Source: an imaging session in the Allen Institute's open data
# Inhibitory cells in visual cortex tilt slowly as a film repeats and reset in seconds when a new one starts

For 27 minutes a mouse watched the same 81-second film go round and round. Apart from a steady dimming, the average activity of the inhibitory neurons in its visual cortex changed little, but the work changed hands. One set of cells, crowded near the brain's surface, grew quieter as the showings went by. A smaller set, scattered through the depth of the tissue, grew more active. The exchange took about ten showings. Then a different film appeared, and it was undone within about three seconds.

With running set aside, the same two sets also tended to move in opposite directions from moment to moment, and they tilted just as far when no film was playing. Repetition therefore seems to lean on a seesaw that the circuit already contains. This comes from one mouse and one ending of one loop.

## The circuit and the experiment

Other work divides cortical inhibitory neurons into a few families, named for marker genes. Parvalbumin (PV) cells inhibit the bodies of excitatory neurons, and somatostatin (SST) cells inhibit their dendrites. VIP cells, commonest in the upper layers, inhibit SST cells and are inhibited by them in return (Millman and colleagues, eLife, 2020). Layer 1, just under the surface, has its own inhibitory cells, many marked by NDNF. In auditory cortex these too are held in check by SST cells (Abs and colleagues, Neuron, 2018). A shift of activity between families can thus change where inhibition lands without much changing its total.

In this Allen Institute session, a five-month-old female mouse carried the calcium indicator jGCaMP8s in inhibitory neurons of all families, with nothing to tell the families apart. Eight planes in primary visual cortex, each 400 µm across and from 35 to 348 µm deep, were imaged about 11 times a second. They held 535 cells, counting once those that appeared in two planes.

The mouse was head-fixed on a running disc and had no task. It saw 26 minutes of films shown once each, then the loop of 20 showings, then 24 more minutes of films shown once. "New" here means new within this session. The films themselves were not available to me. The cells responded to film starts and changes two seconds after the logged times, and all timings below are corrected for that offset.

Activity is given as a percentage of each cell's average fluorescence over the session. Unless stated otherwise, light from the surrounding mesh of fibres, the neuropil, has been subtracted, and slow changes are given with the effect of running removed.

## 1. The end of the loop splits the cells two ways

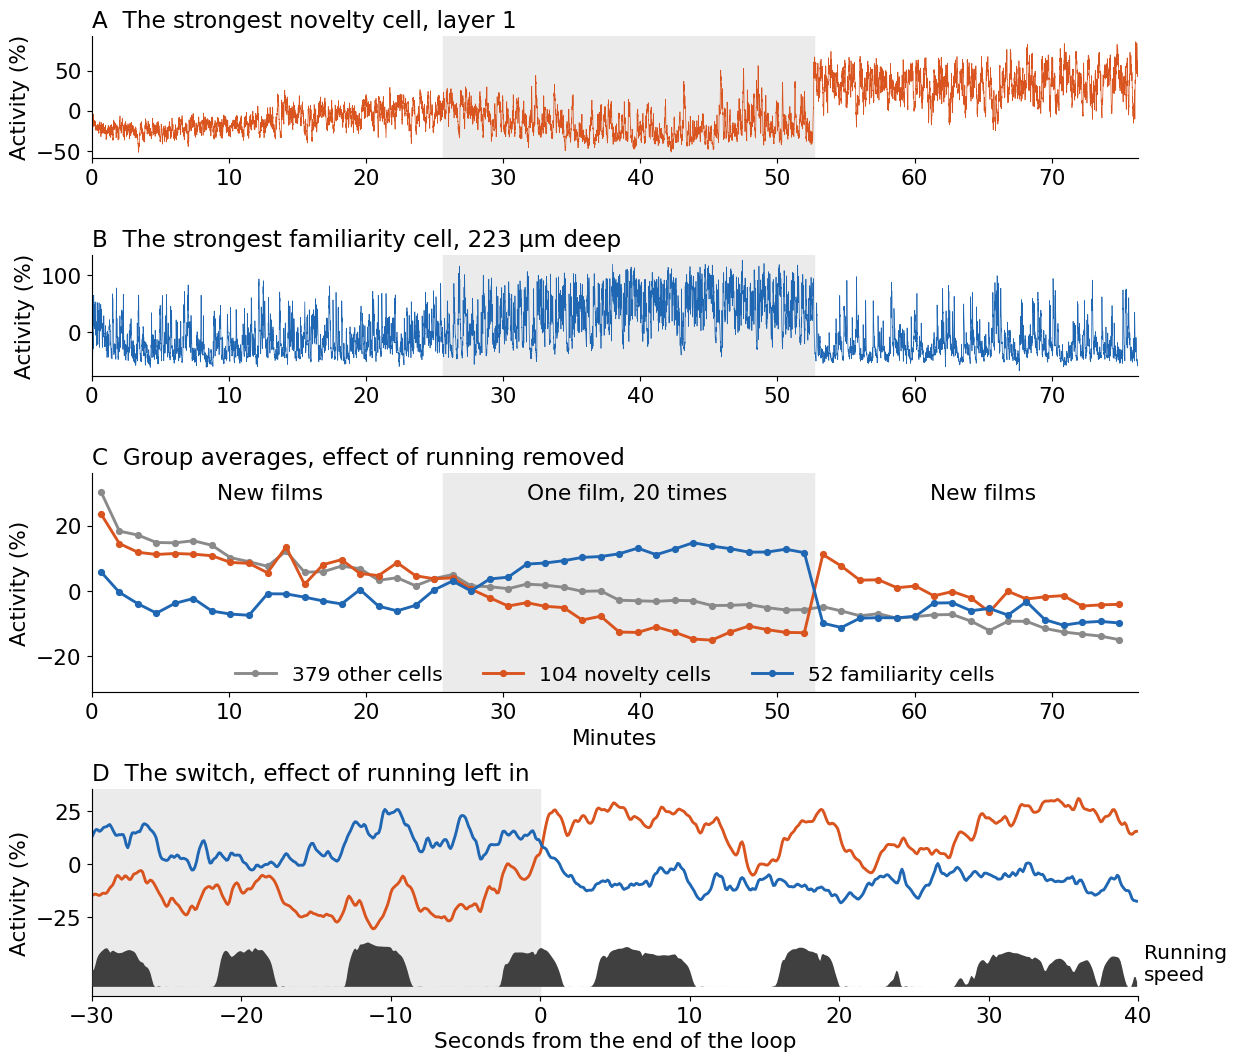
When the loop gave way to new films, 104 cells (19%) stepped up and 52 (10%) stepped down. The step compares the 162 seconds on either side of the change. A cell counted if its step exceeded three standard deviations of its own steps at other times. I call the first group novelty cells and the second familiarity cells, as descriptions only: they are the two ends of a continuous spread. Their median steps were +20% and −20%, while the average of all cells rose by just 2%.

At a typical moment elsewhere in the session, one cell passed this test. At the start of the loop, six did. The only comparable counts, up to 144, came in the first eleven minutes, when the focus was drifting fastest and nearly all of those cells dimmed. A change of film was not enough in itself. None of the other 53 changes between films moved the two groups apart or together by even half as much.

The switch was fast. The novelty cells were already climbing, as they usually did in the film's closing seconds, but within half a second they exceeded anything they had done at that point in the previous twelve restarts. The familiarity cells stayed below their earlier range from three seconds on. Calcium signals fall more slowly than they rise, so this does not establish which group moved first.

The gap between the groups, novelty cells minus familiarity cells, swung from about −25 percentage points late in the loop to +21 just after it. That was near the +16 of the session's first ten minutes and above the +9 of the ten minutes before the loop, to which it settled in about five minutes. Recovery from general fatigue would hardly be so quick, and the screen never paused. More probably, the state of the circuit depends on what it is currently being shown.

## 2. The step undoes a change that took ten showings to build

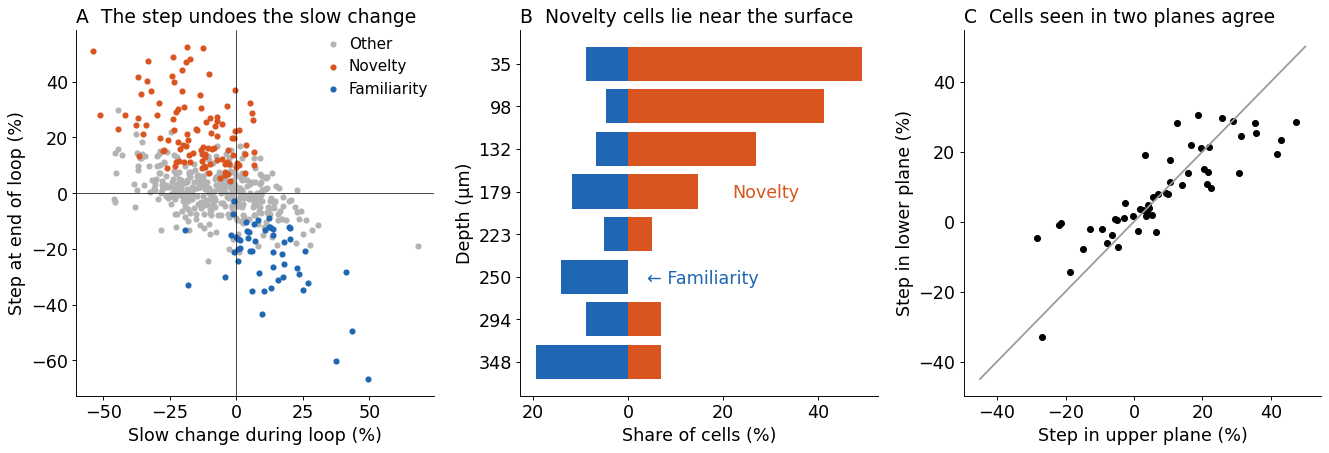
The gap between the groups was about +1 point on each of the first two showings. It reached −6 on the third, −13 on the sixth and −24 on the tenth, and then roughly levelled off. Its time constant was close to six showings, or eight minutes. The gap had already been sliding before the loop, but only a quarter as fast. The pictures were identical each time, so a change of content cannot explain this growth. Content may add a little to the step, because even the first showing sat at the low end of the range for films shown once.

Between the first two showings and showings 14 to 18, 45 of the 52 familiarity cells gained activity, and the group's median change was +11%. Of the 104 novelty cells, 92 lost activity, with a group median of −13%. The remaining cells dimmed by 7%, part of a decline that ran through the whole session and probably reflects bleaching and drifting focus. About half of the novelty cells' fall may be that general decline. The familiarity cells rose against it.

Across all cells, the slow change predicted the later step in the opposite direction. The correlation was −0.54, or −0.74 after allowing for each cell's session-long drift, and the two measures came from separate stretches of time. Of the 50 cells that had risen most, 46 stepped down. Of the 50 that had fallen most, 46 stepped up.

Something therefore accumulated over minutes, far longer than ordinary fast adaptation. It could be synaptic change specific to this film, or a gradual shift in the animal's state under monotony. In other work, SST cells in visual cortex became more active as a grating grew familiar over days (Hayden and colleagues, Journal of Neuroscience, 2021). The familiarity cells may show an early form of that process. Whether the change arises here or arrives from elsewhere is unknown.

Drifting focus does not explain the step. The focus did move, by 7 to 12 µm, and 52 pairs of images that caught the same cell in two planes show its effect. Over the session the upper image typically brightened by 11% and the lower dimmed by 56%. A sudden slip would likewise push the two images apart, yet their steps at the end of the loop agreed, with a correlation of 0.85. Nor did the step come from the neuropil, which changed by less than 2% around either group. Without neuropil subtraction, the cells still stepped by +9% and −7%.

## 3. Novelty cells gather under the surface

Novelty cells made up 49% of the cells at 35 µm, in layer 1. Their share fell to 41% at 98 µm, 27% at 132 µm and 15% at 179 µm. Below 200 µm they were 11 of 251 cells, or 4%. Familiarity cells appeared at every depth, making up 6% of the top three planes and 12% of the bottom four.

Deep cells gave noisier signals, which could hide some steps. But the plane at 250 µm followed the film as reliably as layer 1 did, and it held no novelty cells among 78, against 11 familiarity cells.

My guess is that the novelty cells are mostly layer 1 cells and VIP cells, and that many familiarity cells are SST cells. The depths fit, and in trained mice VIP cells are driven by novel images and suppressed by familiar ones (Garrett and colleagues, eLife, 2020). If so, repetition hands control of the excitatory cells' dendrites from layer 1 cells to SST cells.

Two observations resist a tidy account. Five familiarity cells lay in layer 1, where SST cell bodies are not expected. And Hayden and colleagues found that PV cells in layer 4 also fade with familiarity and revive with novelty. The deeper planes here probably contain many PV cells, yet few cells there behaved that way. PV cells may need days of exposure, or may differ between layers.

## 4. The seesaw also moves without repetition

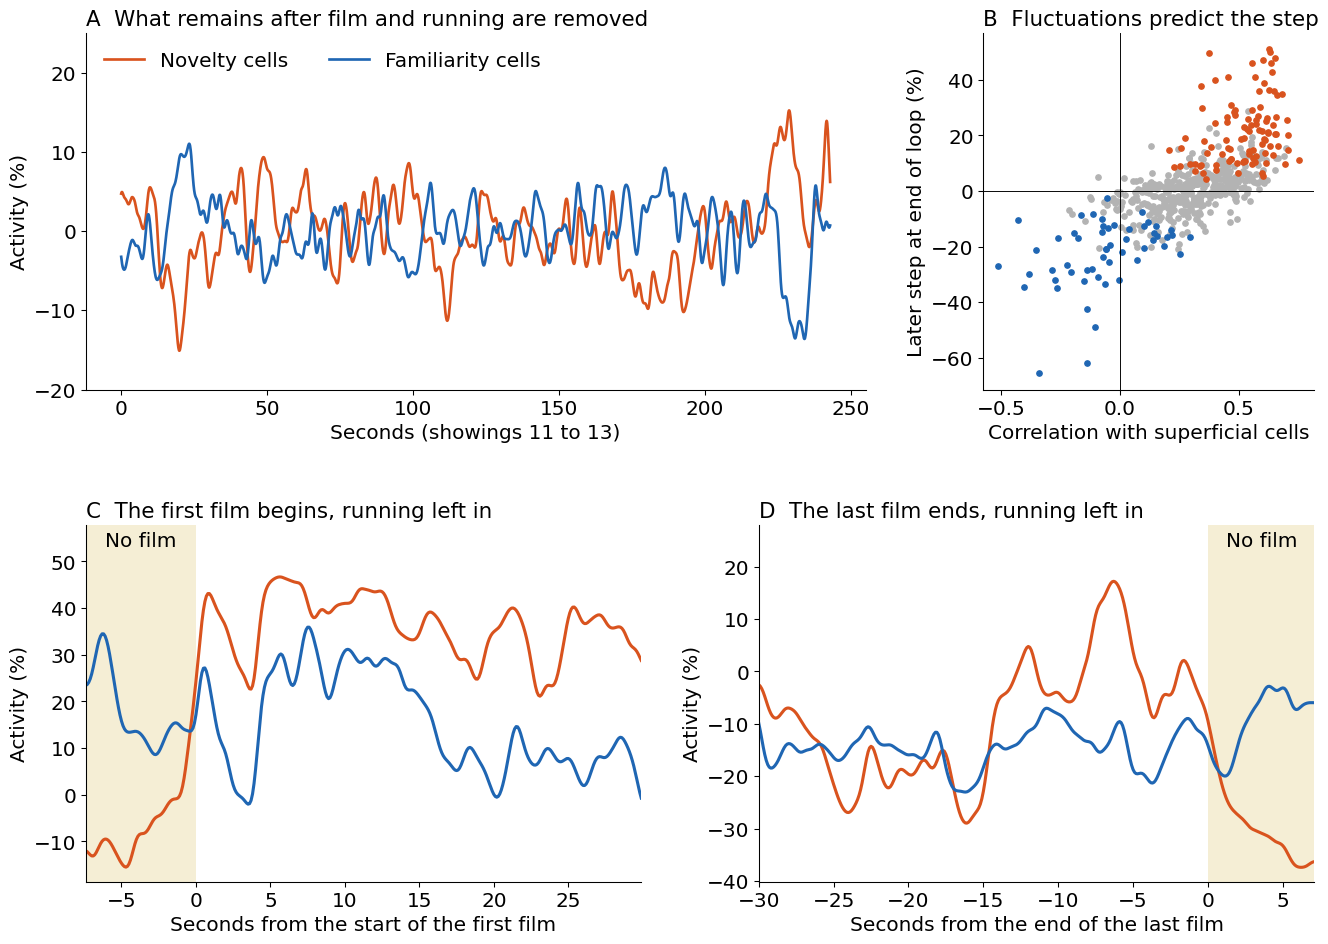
With the average response to the looped film and the effect of running set aside, the cells still fluctuated on a timescale of three to four seconds. When the novelty cells rose, the familiarity cells tended to fall. The two group averages had a correlation of −0.41, where chance stayed within about ±0.14. It was negative in every one of the first 18 showings, none of which was used to measure the step. Running, which lifts both groups, hid the opposition when left in (+0.14).

Such opposition was unusual in this population. Other cells, matched to the familiarity cells in depth and brightness, moved with the novelty cells, at +0.62. The novelty cells were also a tight ensemble. Pairs of them correlated at 0.29 on average, against about 0.1 for pairs of familiarity cells or of other cells.

These fluctuations foretold what a cell would do when the loop ended. The more closely a cell moved with the average of the top three planes, the more it later stepped up. That relation had a correlation of 0.72 across all cells, and between 0.60 and 0.77 within each plane. Activity from before the loop predicted the step almost as well (0.66), so repetition did not create the division.

The strength of the opposition depends on removing neuropil light, which adds a shared signal to every cell. With that light left in, the group correlation was near zero. The brightest quarter of each group, the least contaminated cells, stayed opposed even then, at −0.29.

The seesaw also tipped when no film was playing, though only seven seconds were recorded at each end of the session. With running left in, the gap was −24 before the first film and +22 over the next minute. When the last film ended, it fell from +1 to about −27 within four seconds, as low as late in the loop. The novelty cells fell sharply, while the familiarity cells rose a little, unexpectedly if they are visually driven SST cells. The tilt is therefore no unique signature of familiarity. It may mark having nothing new to watch.

Mutual inhibition between SST cells and the superficial families could produce such a seesaw, and would let a modest change of input tip it quickly. A common signal that excites one group and suppresses the other would look the same. Arousal is the obvious candidate, since inhibitory subtypes are known to differ in how they follow brain state (Bugeon and colleagues, Nature, 2022).

## 5. Running lifts nearly all the cells and does not explain the tilt

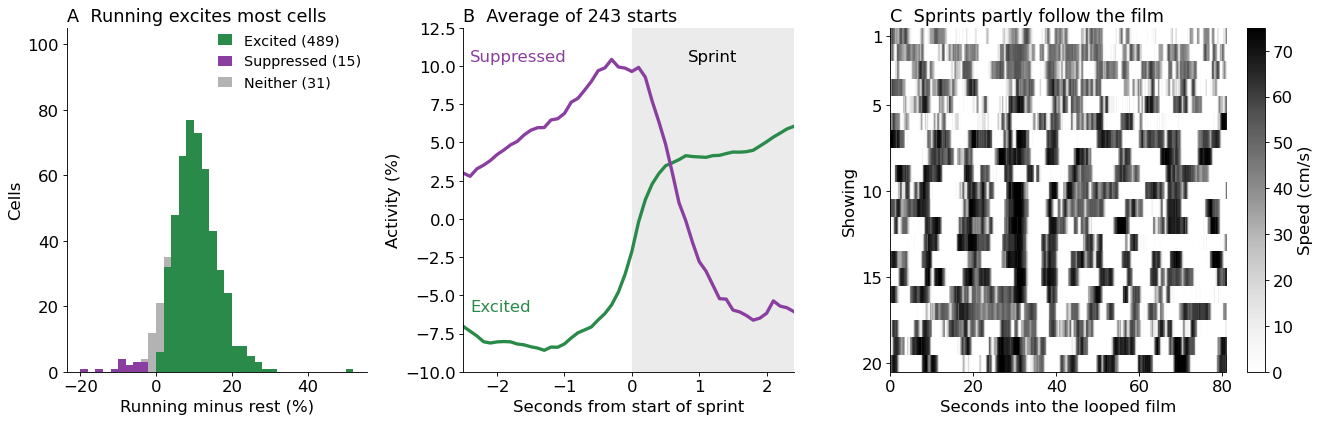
This mouse was a sprinter. It ran for 56% of the session, in 643 bouts with a median length of 3.4 seconds and a typical speed of 45 cm/s, and covered about a kilometre.

At matched moments of the looped film, running raised activity in 489 cells (91%) and lowered it in 15 (3%). The median effect was 10%, ranging from 13% at 132 µm to 5% in the deepest plane. Each cell kept much the same relation to running during the other films (correlation 0.92). Both images brightened in 47 of the 52 two-plane pairs, which argues against movement of the brain as the main cause. Such broad excitation agrees with earlier findings that VIP, SST and PV cells all become more active when a mouse runs during visual stimulation (Pakan and colleagues, eLife, 2016).

The excited cells began to rise almost a second before a sprint. They had completed about a quarter of their rise while the disc was still at rest. A preparatory or arousal signal probably reaches them ahead of the first stride, although scenes that prompt running could contribute. The suppressed cells climbed during the pause, peaked just before the sprint and fell over the next one to two seconds.

Running and repetition sorted the cells differently. A cell's running effect said almost nothing about its step (correlation 0.10). Running excited both groups, the novelty cells by 10% and the familiarity cells by 6%, whereas the end of the loop drove them apart. The steps were +16% and −19% with the mouse standing still, and +20% and −21% when it ran at matched speeds.

The behaviour was not indifferent to the film, however. At the extremes, the mouse was running on 19 of 20 showings nine seconds into the film, and on only 4 at about 35 seconds. Speed profiles correlated between showings at 0.12, weakly but above all of 1,000 shuffles. Sprints also quickened, from 39 cm/s in the first six showings to 55 cm/s in the rest, and fell back to 39 cm/s from about half a minute after the loop ended. The cells changed first on both occasions. Half of the tilt was in place before the sprints quickened, and the reset was complete while the mouse was still sprinting as before. Even so, the animal's state evidently changed, and I had no pupil measurement. The tilt could be the cortical expression of waning and returning interest.

## 6. The cells go on reporting the film throughout

The tilt left the cells' account of the film largely intact. With running discounted, a typical cell's response correlated at about 0.46 between two single showings, against a chance limit of 0.03. Novelty and familiarity cells were equally reliable. On held-out showings, the film alone accounted for a median 34% of a cell's variance beyond what running explained, and running for 14% beyond the film.

Together the cells identified the current half-second of the film, out of 162 possibilities, 82% of the time. They did equally well in the first five and last five showings. A cell's early and late response patterns correlated at 0.70, a little below the 0.80 found when early and late showings were mixed. Film-locked swings changed roughly in proportion to each group's level. By showings 14 to 18 they had grown by about 15% in the familiarity cells and shrunk by 5 to 10% in the rest.

A likely arrangement is that local excitatory neurons supply the scene-by-scene drive, while a slower influence sets how strongly each kind of inhibitory cell takes part.

## 7. Four unusual cells

The strongest familiarity cell, 223 µm deep and shown in the first figure, brightened by 53% during the loop. It went from intermittent bursts to nearly continuous activity, then lost about half its fluorescence when the loop ended. It was one of the 15 cells suppressed by running.

The largest cell in the layer 1 plane, about 20 µm across against a median of 14, was a novelty cell that running suppressed by 16%. It was the only one of the 104 to be suppressed. Running and new films thus moved it opposite ways.

Another layer 1 cell ran against the trend of its layer. It followed the film with a showing-to-showing correlation of 0.81, among the highest recorded, and dropped by 43% when the loop ended. It rose only modestly during the loop and was brightest before the first film began, so films may suppress it, the looped one less than most.

A familiarity cell at 348 µm was the slowest of all. Its fluctuations lasted about 7 seconds, against a median of 2, yet they recurred faithfully on each showing (correlation 0.72). It may integrate over whole scenes, or it may just clear calcium slowly.

## What remains open

In this session, activity shifted from a superficial set of inhibitory cells towards a scattered set as a film repeated, and a new film reversed the shift at once. The session does not show the cells' molecular identities, or what the excitatory neurons did in response. The looped film also never came back. If its return restored the tilt immediately, the circuit would be expressing a memory of that particular film. If the tilt needed another ten showings, it would be a state that monotony has to build afresh.

